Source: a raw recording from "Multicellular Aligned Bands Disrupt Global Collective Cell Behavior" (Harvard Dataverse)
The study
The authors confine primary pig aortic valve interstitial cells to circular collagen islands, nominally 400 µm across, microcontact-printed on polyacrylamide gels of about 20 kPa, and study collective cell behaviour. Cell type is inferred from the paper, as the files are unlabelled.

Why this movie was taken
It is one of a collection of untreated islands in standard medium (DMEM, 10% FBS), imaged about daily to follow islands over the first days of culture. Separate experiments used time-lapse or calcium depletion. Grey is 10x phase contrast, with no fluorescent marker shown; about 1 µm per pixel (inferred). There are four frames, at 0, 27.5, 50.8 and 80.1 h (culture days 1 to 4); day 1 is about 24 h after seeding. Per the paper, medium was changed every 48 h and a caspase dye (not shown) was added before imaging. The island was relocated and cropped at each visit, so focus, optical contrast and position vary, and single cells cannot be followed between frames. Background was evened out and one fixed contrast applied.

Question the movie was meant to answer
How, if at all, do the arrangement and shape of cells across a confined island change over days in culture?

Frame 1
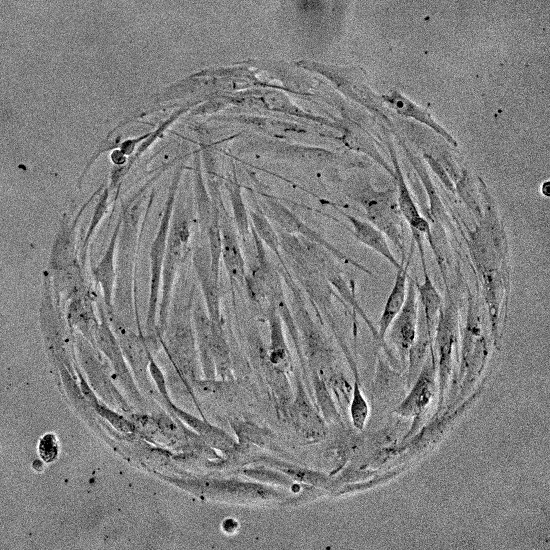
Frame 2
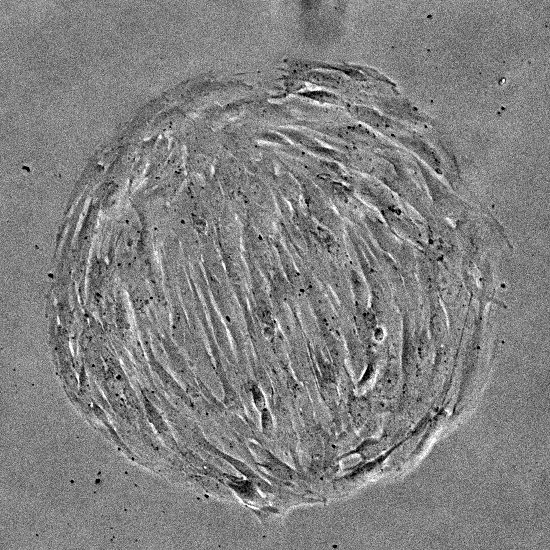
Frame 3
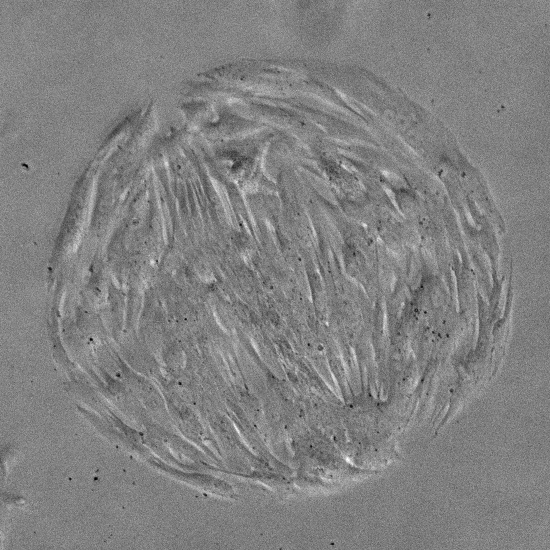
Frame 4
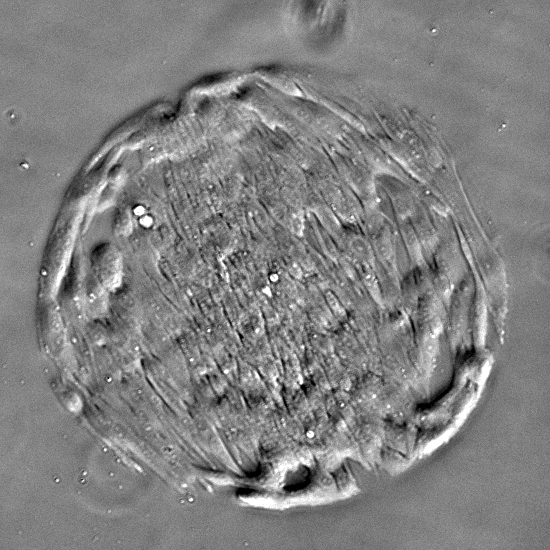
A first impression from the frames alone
The later rim notch opens close to where the spindle fan converged on day 1. Frames: at 0 h interior spindles and fine crossing processes converge just inside one stretch of rim. At the third frame the deep notch opens within a few tens of µm of that focus, with mixed cell angles and a branched, star-like cell profile beside it. Established: elongated cells aligned along a circular edge must have orientation defects somewhere, often two comet-like ones near the ends of the interior axis, and stress and density can be abnormal at such defects in other cell sheets. Inference: the fan could be an early defect core that marks where the rim will fail two days later. The match rests on one site in one island, with no cell tracking.

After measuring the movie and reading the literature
Rim gaps open near ends of cell alignment
In four of four small islands of cells (probably heart-valve cells), the main gap that later opened in the rim lay within about 26 degrees of one end of the direction in which the inner cells lined up on day 1, but the day-1 pattern's exact focal points did not predict the gap in general.

The cause was not tested: there is no tracking, force map or blinded scoring here. The specific idea that day-1 defect cores mark the failure site was tested in four islands and not supported (mean miss 31.5 degrees, p=0.23).

Elongated cells aligned along a circular edge must have singular points inside. Earlier work on spindle cells in discs puts two comet-like defects at opposite ends of the interior axis, near 0.67 of the radius (PMC8767198). This island obeys that on day 1: defects at about 115 and 287 degrees, about 0.7 R, with the spindle fan converging at 115 degrees.

The observation itself is right. On day 3 a notch 32 px deep spans 115-123 degrees, its floor about 15 px from the fan focus. Landmarks fixed to the gel rule out re-cropping or rotation, and the notch is plain by eye, so background flattening did not make it. But a rim step at 91-103 degrees exists on day 2 and another gap opens on day 3 near the opposite defect. With three gaps, such a match arises by chance about one time in five.

Across islands a broader pattern holds. In 4 of 4, the main gap lies within 26 degrees of a day-1 axis end (mean 11.8, about 45 expected, p=0.003; p=0.011 without this island). Day-2 defects do as well (mean 8.8, p=0.0008; 27 degrees at worst if another gap is chosen for 20-1). Reasonable changes of gap choice do not remove either result. With no choice at all, late indentation is still nearer axis ends (29 against 45 degrees, p=0.005), in three islands of four; in this island it is at chance, partly because day-4 optics confuse the edge trace. Day-1 and day-2 indentation shows no bias. The day-1 cores fail because two islands are still disordered then; 20-1 misses by 52-84 degrees.

Seen: gap position, axis and defects. Untested: that pull by aligned contractile cells tears the rim where their axis meets it. Defect core and band end coincide and cannot be told apart. Daily sampling also hides when gaps open or heal, and four unblinded islands support no wider claim.

The source paper could not be opened. Its title concerns aligned bands, and I recall, unverified, that it reports raised traction and detachment at band ends. Hole formation at defects is described in epithelial sheets. I judge this a real but modest case of a known kind; what may be left is that the axis foreshadows the gap site by a day or more.

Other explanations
1. Coincidence. For: this island alone gives P 0.065, or 0.19 with three gaps, and its unselected indentation is at chance. Against: 3 of 3 other islands put the main gap near an axis end (axis p=0.011). About 15%. 
2. Defect core itself as stress or density singularity is the seed. For: day-2 cores are 4-27 deg from the main gap in 4 of 4; on day 3 a mapped core lies beside this notch. Against: cores always lie close to an axis end, so the two are confounded; day-1 cores fail; unselected indentation is no nearer to day-2 cores than to axis ends (30 vs 29 deg). About 12%. 
3. Local flaw in printed collagen or adhesion. Against: repeats near axis ends in 4 islands. Not directly testable here. About 5%. 
4. Imaging or cropping artefact. Rejected for the notch: visible by eye with stable landmarks. 
5. The gap reorients the cells. Against: interior axis is 109, 112, 114, 108 deg on days 1-4, set before the notch. Possible for late local orientation only. About 3%.

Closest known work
Nearest paper opened: PMC8767198. It reviews Duclos et al. 2017: spindle-shaped cells in a disc form two +1/2 defects, at a predicted 5^(-1/4)=0.669 R. Same geometry and the day-1 cores here (about 0.66-0.77 R) fit it. Differs: no rim failure in the passages read. 
PMC13469578 (opened): model, with summary of MDCK experiments on polyacrylamide in which half-integer defects precede and localise holes. Same principle; differs in epithelial cells and interior holes. 
PMC8478414 (opened): rat fibroblasts on 344 um discs align radially at the rim and retract on soft substrates; differs in collective retraction rather than gaps at axis ends. 
PMC13594122 (opened): +1/2 defects bias myoblast fusion; cites monolayer rupture at defects. 
PMC10019763 (opened): +1/2 defects control crisscross bilayering; no edge failure in passages read. 
Source PMC10334361: tried, not readable; probably the closest of all. 
What is left as new against the opened papers: in 4 islands, the main rim gap appears near an end of the alignment axis already set on day 1. Against the unread source paper, possibly only the day-ahead timing.

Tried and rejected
First texture mask over-filled the rim and caught the smudge; replaced. Second radial edge trace is good at deep gaps but gives false dips at faint rim and in early frames; main gaps were therefore chosen from trace plus polar strips by eye, unblinded. 
Measurements against my reading: end-versus-flank indentation favours axis ends clearly in main f3, 24-2 f3, 20-1 f4 and 9-1 f4 (0.45/0.07, 0.41/0.05, 0.60/0.01, 0.23/0.00), but is level in 20-1 f3 (0.30/0.28) and reversed in main f4 (0.06/0.18) and 9-1 f3 (0.08/0.21). On day 1, 20-1 already shows an end excess (0.49/0.17), from trace noise or real rim irregularity. Unselected indentation in main is at chance. The second gap in 9-1 is 28-35 deg from the axis ends. For 20-1, choosing the larger day-4 gap moves the day-2-defect distance from 4.5 to 27 deg. 
Day-3 cores vary with smoothing. A phase-correlation call failed, replaced by landmarks. Searches found no direct report of rim failure at defects in confined fibroblasts.

